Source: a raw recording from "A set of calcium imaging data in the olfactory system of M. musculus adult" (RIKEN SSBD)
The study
In vivo two-photon GCaMP imaging of the adult mouse olfactory system, from sensory neurons to mitral/tufted cells, comparing activity during nasal airflow (natural breathing, artificial sniffing or continuous flow) and during odors at several dilutions.

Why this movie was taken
It is one of many odor recordings. A living, tracheotomized mouse received artificial sniffing (one cycle per 0.6 s, inferred) and para-anisaldehyde at 1:100 (inferred from the file name). GCaMP3 reports calcium in mitral/tufted cells, probably their dendrites in glomeruli (inferred). Both panels show the same 509 x 509 µm field. Left: fluorescence, gray. Right: dF/F against the mean of 48-53 s; black no change, red to yellow to white increase, blue to cyan decrease. 88 frames, 0.429 s apart, 3-frame running mean, cover 39.9-77.3 s of an 81 s recording. Stimulus times were not recorded; onset near 55 s is inferred from other sampled trials of the series. No motion or bleaching correction; single sniffs are not resolved and fast flicker or banding may be aliasing.

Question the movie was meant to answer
Does fluorescence change around the presumed odor time, and if so where, in which direction and for how long?

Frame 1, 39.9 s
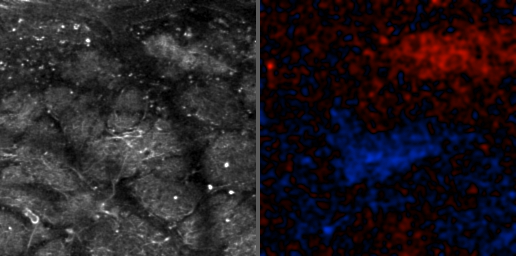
The olfactory bulb's glomerular layer fills this field: rounded patches of neuropil separated by darker borders, where cell bodies of periglomerular and other juxtaglomerular cells that probably lack GCaMP3 would sit. In each glomerulus, axons of olfactory sensory neurons that share one odorant receptor release glutamate onto the apical dendrites of mitral and tufted cells, while local interneurons restrain both sides. The mottled texture within patches is probably those dendritic tufts, and the brighter threads between them are probably larger dendrites. Calcium entering during depolarization brightens GCaMP3, so each glomerulus reports the output neurons of one receptor channel.

Artificial sniffing is already driving air through the nose. In other work, breathing-locked activity of the bulb originates mainly in sensory neurons that feel air pressure (PMC8007577), so the bulb need not be silent before odor. The experiment asks how para-anisaldehyde changes this ongoing activity.

Some 15 s before presumed onset, the glomeruli are not at one uniform level. The elongated bright glomerulus sits about 13% above its 48-53 s reference, whereas the central one crossed by bright dendrites sits about 10% below its own. Such glomerulus-sized, opposite offsets argue against uniform bleaching and probably reflect slow or sniff-related fluctuation, although aliased sniffing or slight focus drift could contribute. A glomerulus in the lower-edge corner and a small triangular body among the lower dendrites, probably a cell, are also low. Elsewhere the differences are weaker and mostly fine-grained noise.

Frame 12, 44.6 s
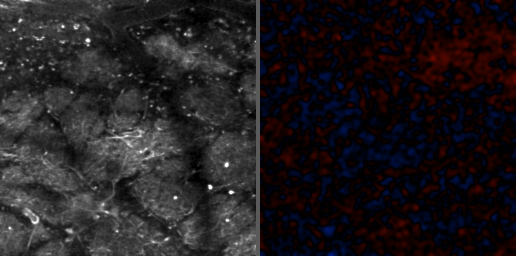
The mitral and tufted tufts are idling under the sniffing airflow, with weak fluctuations around their reference and no sustained response. The central glomerulus, well below reference at 39.9 s, is slightly above it by 40.8 s, then alternates weakly below and above, ending slightly below. The elongated glomerulus does roughly the reverse, its excess fading and returning.

This repeats about every 1.5 s, which is what a 0.6 s sniff would produce when sampled every 0.429 s. A sniff-locked calcium rhythm is therefore more likely than the slow fluctuation I suggested. The cause is probably airflow-driven sensory input, although sniff-linked tissue movement could contribute. The opposite timing may reflect different sniff phases in the two glomeruli, but line-by-line scanning also samples them at different moments.

The strong initial offsets do not recur and may reflect less averaging at the clip's start. An odor response will have to outlast this alternation.

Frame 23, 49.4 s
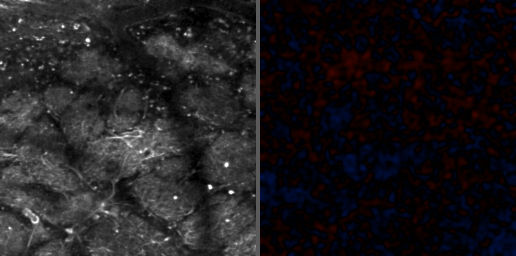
The mitral and tufted tufts keep cycling weakly with the airflow. The central glomerulus dips at 44.6 s, rises at 45.5 s, dips at 46.3 s, then dips most clearly and across its whole tuft at 47.6 s, before nearly returning to reference. The elongated glomerulus is raised at 44.6, 46.3 and 47.6 s, below reference at 48.5 s, and faintly raised again by 49.4 s. This still fits the 1.5 s sniff alias. The deeper dip is brief, so it is not sustained inhibition. Frame averaging should mute the rhythm, so the underlying sniff-by-sniff calcium swings may be larger than they appear.

A small triangular body among the dendrites near the lower glomeruli behaves differently. It lies below reference at several moments through 48.5 s, but is brighter and no longer below reference at 49.4 s. It may be a tufted cell body or a dendritic swelling with its own calcium rise, though slight focus drift could mimic this.

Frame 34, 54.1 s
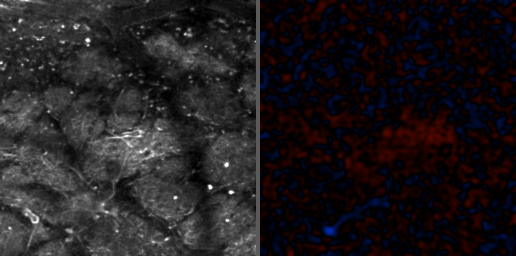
The triangular cell body noted at 49.4 s now looks like part of one neuron that has finished a small calcium rise. It sits above reference at 50.2 and 51.9 s, then below it at 53.2 s; by 54.1 s a curved process running from it toward the lower glomeruli has dimmed with it, while surrounding neuropil has not. This cell-shaped change favours calcium over focus drift, and suggests a tufted cell, probably an external one, with its dendrite. Because the rise fell inside the 48-53 s reference, the drop is probably a return to rest rather than inhibition.

The central glomerulus keeps its sniff-locked alternation. Its tufts rise by 2-4% at 49.8, 51.1, 52.8 and 54.1 s and dip between, most clearly at 52.4 s. Those peaks average about 1.5 s apart, as a 0.6 s sniff sampled every 0.429 s should give. The rise at 54.1 s fills much of the tuft but is no larger than its predecessors and arrives on schedule, so it is probably airflow drive rather than early odor input.

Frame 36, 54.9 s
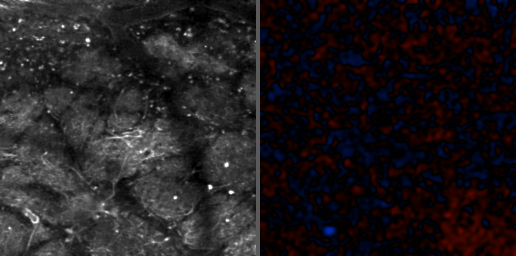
The central glomerulus's mitral and tufted tufts have let their calcium fall back. The rise at 54.1 s weakens at 54.5 s and leaves only a small remnant along one edge by 54.9 s, while part of the tuft dips slightly below reference. That brief course favours another airflow-driven fluctuation over the start of a sustained odor response.

The lower-edge neuropil, on the side away from the triangular cell, takes its turn next. Tufts there rise by about 4-6% at 54.5 and 54.9 s, across two neighbouring glomeruli, a larger one and a smaller one in the corner. Both rose by as much or more at 40.8 s, and the corner one again at 45.5 s, so this is probably their own phase of the sniff rhythm rather than the first odor-driven glutamate. The lag behind the central glomerulus may reflect a different sniff phase or scan timing.

The triangular cell body stays below reference while its process returns to near it. The body may simply be slower to recover, but the process signal is close to the noise.

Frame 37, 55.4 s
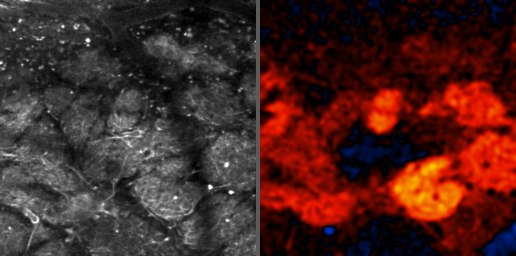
Odor-driven input has now reached the bulb: within one frame step, mitral and tufted tufts in many glomeruli load with calcium together, far above the earlier airflow flicker. Para-anisaldehyde in an inhaled sniff has probably excited several receptor channels, whose axons release glutamate onto these tufts. The large round glomerulus beside the central one responds most, followed by the small paired tufts above the central one, two glomeruli on the right and broader neuropil on the left. Signals fill the tufts and stop near their borders, while bright puncta inside stay unchanged, so a gain change or movement is unlikely. The running mean probably mutes and slightly advances this onset.

The central glomerulus instead dips below reference, but by no more than in earlier sniff troughs. The lower-edge pair now splits. The larger glomerulus keeps rising, to about 11%, so it is weakly driven by the odor, while the corner one drops from about 4% above reference to 7% below. That is already deeper than its other baseline dips, so interneuron-mediated inhibition is plausible there. The triangular cell body remains low.

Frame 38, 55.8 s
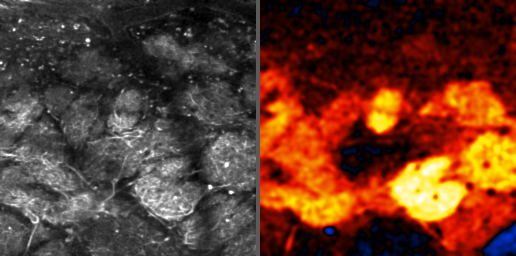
Odor-driven calcium keeps building in the same mitral and tufted tufts, with no clear spread to new glomeruli. The large round glomerulus still leads, followed by the small pair, the right-hand glomeruli and the left neuropil, and the raw fluorescence of the strongest tufts is now visibly brighter. This preserved ranking probably reflects each receptor's affinity for para-anisaldehyde. The elongated glomerulus, bright at rest, rises only faintly, so resting brightness does not predict the response. Calcium may be summing over successive sniffs, but the running mean would also spread one abrupt jump over several frames.

The central glomerulus climbs back almost to reference, leaving only scattered low patches. That weakens my suggestion of inhibition there: its receptor channel may simply be poorly driven, or weak excitation may be offsetting inhibition. The patch at the lower-edge corner stays clearly below reference, so it is now the better candidate for suppression, probably through local interneurons, although neighbouring averaged frames share data.

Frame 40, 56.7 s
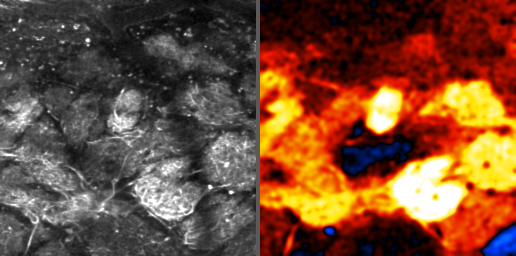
Mitral and tufted tufts in the odor-driven glomeruli are still gaining calcium, but the rise is slowing. Averaging could spread one abrupt jump over about three frames, to 56.2 s; the further gain at 56.7 s, clearest in the small pair, therefore favours continued loading, probably over successive sniffs and through GCaMP3's slow kinetics. The large round glomerulus still leads but is at the top of the display range, so its plateau cannot be judged. The upper right-hand glomerulus has largely caught up with its lower neighbour, while part of the elongated glomerulus rises weakly, perhaps because its receptor binds this odor less well.

The central glomerulus drops again across its middle, despite strongly excited neighbours. This revives interneuron-mediated inhibition as an explanation, although the dip, near-recovery and renewed dip since 55.4 s could still be sniff rhythm. The lower-edge corner stays low throughout, whereas weaker low patches beside it largely disappear.

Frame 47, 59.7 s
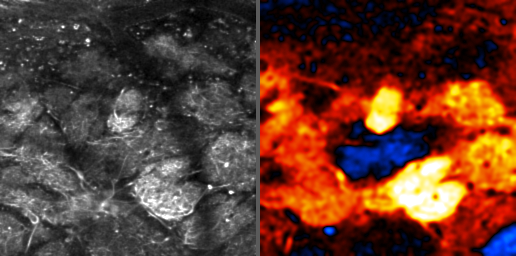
Odor-driven excitation passes its peak and sags slowly, while suppression in the central glomerulus deepens. Calcium in the excited mitral and tufted tufts holds until about 57.1 s, then declines, most clearly in the left neuropil and the two right-hand glomeruli. The large round glomerulus still leads. In the small pair, the lower tuft holds its calcium longer than the upper, consistent with two separate glomeruli. This gradual sag suggests adapting sensory neurons or presynaptic inhibition of their axons during continued odor; abrupt odor removal would probably clear GCaMP3 faster. The elongated glomerulus's weak response has mostly gone.

The central glomerulus stays below reference for three seconds, and from 58.0 s the low zone spreads through most of its tuft. That outlasts the sniff alternation and favours real suppression, probably through interneurons driven by neighbouring glomeruli. It deepens as its neighbours decline, perhaps because its own weak excitation, or out-of-focus light from them, had been masking it. The lower-edge corner remains low too.

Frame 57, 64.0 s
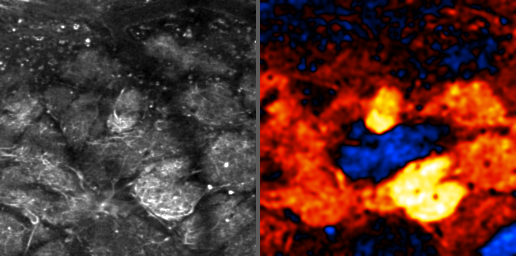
The bulb now holds a stable pattern of excitation and suppression, with the excited side slowly weakening. Mitral and tufted tufts in the right-hand glomeruli and left neuropil keep losing calcium, and the large round glomerulus finally drops from the top of the display range, though it still leads. In the small pair the upper tuft fades while the lower mostly holds, strengthening the case for separate glomeruli. With no abrupt collapse, odor is probably still arriving and driving adapting input; bleaching may add to the sag. In other work, such fading of glomerular responses was traced to the sensory neurons themselves (PMC4585128).

The central glomerulus stays low, by about 15% at its core, and its suppressed zone creeps toward the right-hand glomeruli. The sniff rhythm has not vanished: small rises still appear at 60.5, 62.2 and 63.5 s, but on a lowered level and at about half their size before odor. Inhibition therefore probably weakens the airflow-driven input without abolishing it, although out-of-focus light from rhythmic neighbours could supply part of the remainder. Suppression persisting as its neighbours weaken suggests that interneuron inhibition does not simply track their calcium. A thin strip at its upper border stays slightly raised, probably a dendrite passing through from an excited cell, so the decrease is not a blanket optical loss.

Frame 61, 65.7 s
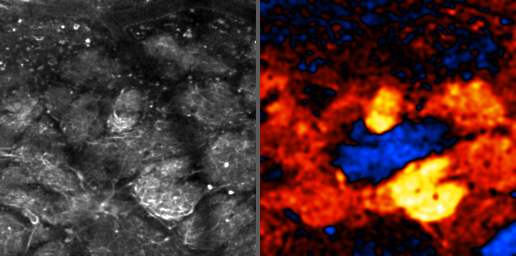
The odor-driven pattern holds about ten seconds after onset, while the excited mitral and tufted tufts keep losing calcium slowly. Between 64.0 and 65.7 s the large round glomerulus, the lower right-hand one and the left neuropil lose about a sixth to a fifth of their signal, the lower tuft of the small pair less, and the upper tuft and upper right-hand glomerulus end almost level. Part of that spread is the sniff rhythm: each channel ripples every 1.5 s with its own phase, so two chosen moments catch some at a peak and others in a trough. The ranking of channels is preserved. The drop is gradual, without the faster collapse expected if odor had stopped, so continued delivery with adapting sensory input remains the likeliest reading.

The central glomerulus stays suppressed, and its low zone advances slightly into the left neuropil. That advance need not mean stronger inhibition: the excitation at this border is in a trough, and a small bleaching drift would shift the boundary the same way. A short process at the glomerulus's lower left border, probably a dendrite, keeps its raised calcium while adjacent neuropil dims, so bleaching alone is unlikely to explain the pattern.

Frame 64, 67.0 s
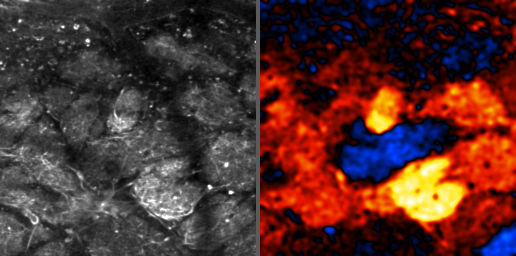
The bulb keeps its odor pattern, and what moves within it now is mainly the sniff rhythm. Mitral and tufted tufts in the left neuropil and both right-hand glomeruli, the small pair and the large round glomerulus all gain calcium after 65.7 s and slip back by 67.0 s. The upper right-hand glomerulus and the small pair peak near 66.1 s; the left neuropil, the lower right-hand glomerulus and the large round one peak one frame later. Rises of this kind have recurred about every 1.5 s through the odor period, as aliased 0.6 s sniffs should, so they reflect odor arriving anew with each inhalation rather than a pause in adaptation. Frame averaging mutes the rhythm, so the true gain per sniff is probably several times larger. The staggered timing may reflect different response latencies, or line-by-line scanning. Bleaching cannot produce a rise and fall.

The central glomerulus remains suppressed through its core, yet its low zone gives back ground along the left border at 66.6 s, in step with the neuropil there. Its advance at 65.7 s was therefore a passing phase of the same rhythm, not spreading suppression. The corner glomerulus stays low.

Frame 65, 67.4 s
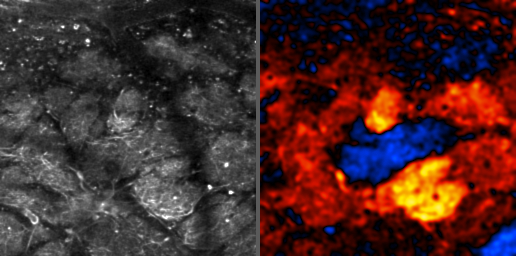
The excited mitral and tufted tufts now lose calcium together, in a larger single-frame step than anything in the slow sag. The large round glomerulus, both tufts of the small pair, the right-hand glomeruli and the left neuropil all dim between 67.0 and 67.4 s, including the strong channels that had been holding. A drop shared by channels that were just drifting in opposite directions points to a common loss of sensory drive. Odor delivery has probably ended, about 12 s after onset, leaving GCaMP3 to report calcium being cleared. One weak sniff could look similar, and the running mean blurs the timing, so continued decline is needed to confirm this.

The central glomerulus stays about as far below reference, and the short process at its border keeps its raised calcium. That argues against a field-wide optical loss. It also suggests that suppression is not released as soon as excitation starts to fall, perhaps because interneuron inhibition, or the recovery from it, is slower.

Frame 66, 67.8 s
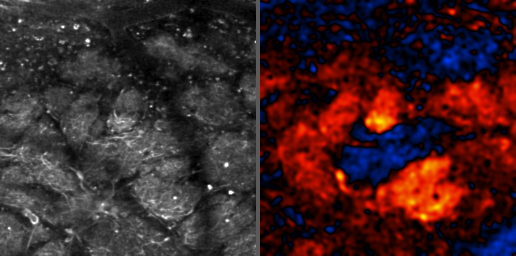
Loss of odor drive now looks more likely, because the strong mitral and tufted tufts keep losing calcium and suppression begins to lift with them. The large round glomerulus falls by another clear step, the lower right-hand glomerulus and upper tuft of the small pair dim, and the lower tuft keeps only a small bright core. The central glomerulus moves back toward its reference, with scattered patches almost there, and the lower-edge corner recovers too. This opposite movement fits excitation and interneuron inhibition relaxing together, so the delayed release I suggested at 67.4 s lasts a frame at most, within the blur of averaging.

The decline is not universal. The glomerulus left of the small pair gains calcium, and the elongated one sinks further below reference. Resumed airflow-driven input or delayed, receptor-specific responses could explain both, but neighbouring averages share data, so a sniff fluctuation remains possible. These differences argue against a common focus shift.

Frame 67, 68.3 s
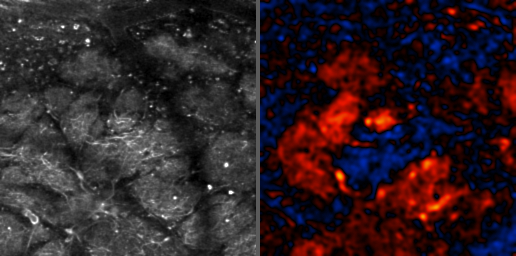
Loss of odor drive is now well supported: in one frame step, mitral and tufted tufts shed more calcium than during several seconds of the slow sag. The two right-hand glomeruli fall nearly to reference, the upper tuft of the small pair empties, and the large round glomerulus drops steeply. What remains there sits in spots and a streak along its lower side, and the lower small tuft keeps a core. These are probably thicker dendrites, which clear calcium more slowly than fine branches, or a few cells still firing.

The glomerulus left of the small pair, its neighbour above and the adjoining left neuropil stay raised. That divergence now spans several glomeruli, so slower decay or a delayed receptor-specific response is more likely than a single-sniff fluctuation.

The central glomerulus remains mostly below reference although its strongest neighbours have collapsed. Suppression therefore lifts more slowly than excitation, and my view at 67.8 s that the two relax together was too simple.

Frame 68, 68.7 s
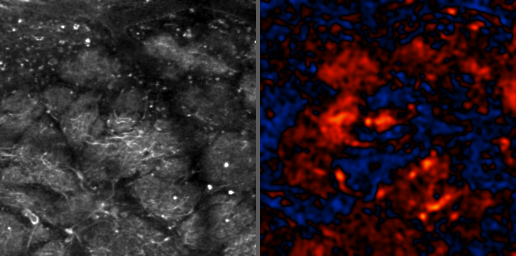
The bulb keeps clearing its odor response, and the left neuropil now joins in: its mitral and tufted tufts lose much of their calcium about one frame after the right-hand glomeruli collapsed. That lag supports slower decay there, so the delayed response I offered at 68.3 s now fits only the glomerulus left of the small pair and its upper neighbour, which stay raised. The large round glomerulus's diffuse signal fades further, while its spots and streak, the lower small tuft's core and the short border process persist, as expected if a few thick dendrites or still-active cells outlast the fine branches.

Released cells move the other way. The triangular cell body, low throughout the odor, passes its reference at 68.3 s and stands about 11% above it now, although the surrounding haze is falling; it was probably inhibited during odor and is now rebounding. The corner glomerulus has climbed back to reference, whereas the central one is still slightly low, touching reference at a small central spot. Release from inhibition thus differs in pace among targets.

The upper small tuft and lower right-hand glomerulus slip below reference. This may be post-odor suppression, though a sniff fluctuation or bleaching could do the same. The elongated glomerulus instead rises above reference, which bleaching cannot explain; airflow-driven input may be returning.

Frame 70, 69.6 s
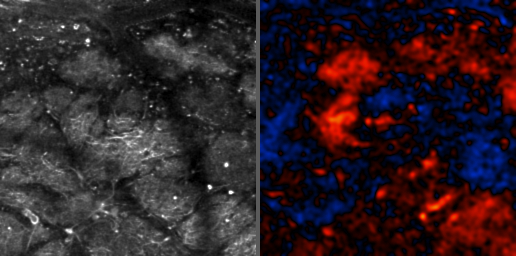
The bulb is now overshooting in both directions: a strongly excited channel falls below its resting level, while suppressed elements rebound above it. Mitral and tufted tufts of the lower right-hand glomerulus sink further below reference through 69.6 s, and the decrease now fills the glomerulus, which favours post-odor suppression over noise or a single sniff. Lingering interneuron inhibition or still-adapted sensory axons could produce it.

The corner glomerulus, held low during odor, climbs from reference to about 12% above it by 69.6 s, and the triangular cell body reaches about 17%. Rebound from inhibition fits both. Rebound cannot be the whole story, however: the larger lower-edge glomerulus beside the corner, weakly excited by the odor, rises at least as much, to about 15%. Returning airflow drive is the simpler explanation there, since both glomeruli followed the sniffs before odor.

The central glomerulus returns nearly to reference, completing most of its slow release. The left neuropil empties, the short border process keeps only a quarter of its signal, and the lower small tuft's core fades, so those remnants were slow clearance. The large round glomerulus keeps its streak, and the glomerulus left of the small pair and its upper neighbour stay raised.

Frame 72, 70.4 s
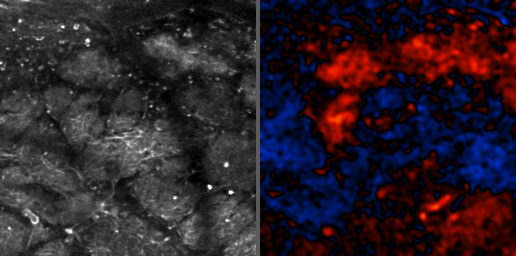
Post-odor undershoot is spreading from a few glomeruli to much of the bulb, while airflow-sensitive channels climb the other way. Mitral and tufted tufts in the left neuropil and the region below it, excited during odor, now sink below reference together, joining the lower right-hand glomerulus. Adapted sensory axons or lingering interneuron inhibition could cause this; bleaching may add to it, but cannot explain the simultaneous gain in the elongated glomerulus, which strengthens along its length by 70.4 s. That channel barely responded to odor, so its rise is probably returning airflow drive, or rebound from its dip at 67.8 s.

The two lower-edge glomeruli stay raised, the larger more than the corner one, both weaker by 70.4 s, so theirs was more than a one-frame flicker. The glomerulus left of the small pair loses some calcium but keeps a bright core. Slow clearance is a poor explanation, because this glomerulus gained calcium after the odor response collapsed; continuing input is likelier.

The central glomerulus slips weakly below reference again. The dip is small and brief, like a trough of the sniff rhythm, so it need not mean renewed suppression.

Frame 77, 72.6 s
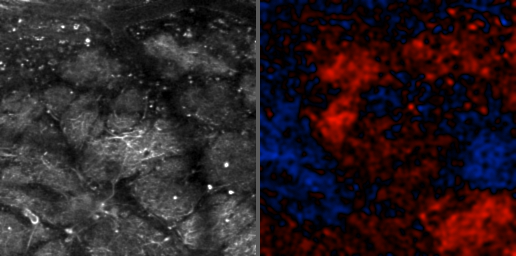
The sniff-driven rhythm is back at full strength in the central glomerulus, on top of slower after-effects of the odor. Mitral and tufted tufts there climb slightly above reference by 70.9 s, slip back in part by 71.7 s and rise again by 72.6 s, while the elongated glomerulus does roughly the opposite. These swings match the pre-odor alternation and are about twice their size during odor, when the rhythm was reduced but not lost. Inhibition thus probably no longer damps airflow-driven input.

The two lower-edge glomeruli stay raised for about three seconds, strongest at 71.3 and 72.6 s. The larger one, weakly excited during odor, is raised by up to about 20%, and the corner one, suppressed during odor, by up to about 10%. Renewed airflow drive with a sniff rhythm on top fits both; rebound from suppression could add to the corner's rise only.

The lower right-hand glomerulus and left neuropil remain below reference, slightly less than at 70.4 s. Lingering adaptation or inhibition remains plausible, with bleaching a possible contributor. The large round glomerulus's streak finally fades, consistent with slow calcium clearance or a few cells ceasing to fire. The core left of the small pair also weakens.

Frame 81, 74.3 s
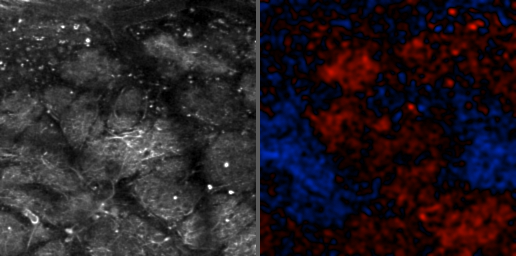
The central glomerulus's mitral and tufted tufts are again following a weak alternation with the airflow. They sit slightly above reference at 72.6 s, fall below it in patches at 73.4 s, rise across the tuft at 73.9 s and ease by 74.3 s. With the 70.9 s peak, these rises average the 1.5 s sniff alias, supporting recovery of airflow-driven input from its odor-time damping.

The slow after-effects persist. The two lower-edge glomeruli fall after 72.6 s, the corner one touching reference at 73.4 s, and regain only part by 74.3 s, so their rebound or renewed airflow drive is probably waning. The left neuropil dips a little again across a broad zone, about as low as at 70.4 s, which is within its small sniff ripple. The lower right-hand glomerulus stays about 9% low with almost no change. Lingering adaptation or inhibition probably holds it down, perhaps with bleaching added.

The glomerulus left of the small pair fades unevenly, while its upper neighbour stays raised about seven seconds after presumed odor end, with a small sniff-rate ripple. That is too long for GCaMP3 clearance alone and suggests continued or airflow-driven input.

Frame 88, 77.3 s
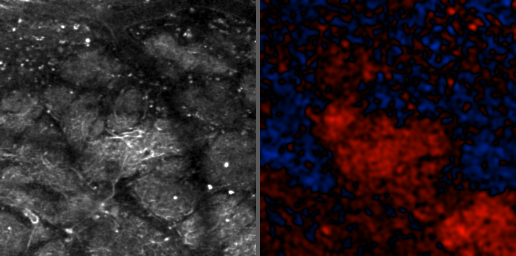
The central glomerulus keeps following the airflow, and the movie's last moment catches one strong sniff phase. Its mitral and tufted tufts rise slightly at 75.5 s, on the 1.5 s schedule, return to reference by 76.4 s, rise at 76.9 s and brighten across almost the whole tuft by 77.3 s. The two lower-edge glomeruli rise with it, while the elongated one, raised from 74.7 to 76.9 s, returns to reference. This mirrors the clip's first frame with signs reversed. Both end frames are noisier, as expected if they rest on fewer independent images, so the rhythm shows there at about three times its muted size. The final brightening is therefore probably one sniff's calcium, not a lasting climb above rest; rebound from odor-time suppression is not needed to explain it.

The upper neighbour of the glomerulus left of the small pair loses about half its remaining signal in the same step, as sniff-locked input with its own phase would.

The undershoot shrinks in the left neuropil and, more gradually, in the lower right-hand glomerulus, from about 9% at 74.3 s to 5%. Bleaching would not reverse, so recovering adaptation or fading inhibition is likelier.

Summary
Olfactory sensory axons excite mitral and tufted dendrites in receptor-specific glomeruli, while local interneurons restrain both; GCaMP3 reports the resulting calcium. From 39.9 to about 55 s, the central, elongated and lower-edge glomeruli alternated weakly every 1.5 s, as aliased 0.6 s sniffs should, probably through airflow-driven input. At 55.4 s many glomeruli gained calcium together. The large round one led, followed by the small pair, the right-hand glomeruli and the left neuropil, probably ranked by receptor affinity. Calcium built to about 57 s, then sagged slowly with a sniff ripple, as adapting input would predict.

The central glomerulus's core stayed below reference from 56.7 s and the corner glomerulus from 55.4 s, probably through interneuron inhibition. The sniff rhythm in both fell by half or more but did not disappear. From 67.4 s excitation collapsed within about 1.5 s, suggesting odor ended. Suppression began lifting at 67.8 s; the corner reached reference at 68.7 s, the central glomerulus at 69.6 s. A triangular cell, low during odor, rebounded to about 17% above reference. Some excited channels undershot, and the central rhythm regained its pre-odor size. By 77.3 s the undershoot had shrunk.

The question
The movie answers clearly that fluorescence changes around the presumed odor time, in both directions. Increases appear in many glomeruli at 55.4 s, remain at 65.7 s and collapse at 67.4-68.7 s, lasting about 12-13 s. Decreases fill most of the central glomerulus, reaching about 17-20% at its core, and the corner glomerulus, about 20-25%; the central one remains slightly low at 68.7 s. Both stand out from the sniff alternation by duration and size. Two sibling trials of the same field and odor show the same pattern and timing.

It answers only partly what causes them. Stimulus times were not recorded, there is no odor-free control, and inhibition is inferred. Averaging blurs timing and mutes the sniff rhythm about fivefold, aliasing hides single sniffs, and uncorrected bleaching or drift limits the reading of weak late changes. The strong offsets in the first and last frames are probably single sniff phases left by reduced averaging.

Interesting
1. The central and corner glomeruli lose both their resting calcium and half or more of their sniff rhythm during odor, and regain both afterwards. Odor-recruited inhibition may damp their airflow-driven input; in other work, excitation and suppression of mitral/tufted glomeruli grow together (PMC11908152). The odor could instead quiet their sensory neurons directly. The suppression is fairly certain, its mechanism is not. Test: image axon terminals and tufts together at sniff-resolving speed, with airflow stopped or interneurons silenced.

2. The lower right-hand glomerulus and left neuropil undershoot after excitation, then partly recover by 77.3 s. Adapted sensory axons or lingering inhibition could cause this; moderately sure, given possible bleaching, although the sibling trials repeat it. Test: vary odor duration, add no-odor trials and block GABA-B receptors.

3. At odor end, the glomerulus left of the small pair, its upper neighbour, the elongated glomerulus and the triangular cell gain calcium while stronger channels collapse. The sibling trials repeat these gains, so they are not chance fluctuations. They may be release from inhibition, a delayed off-response or returning airflow drive; the cause is open. Test: record valve times, vary odor duration, and stop the airflow at odor offset.

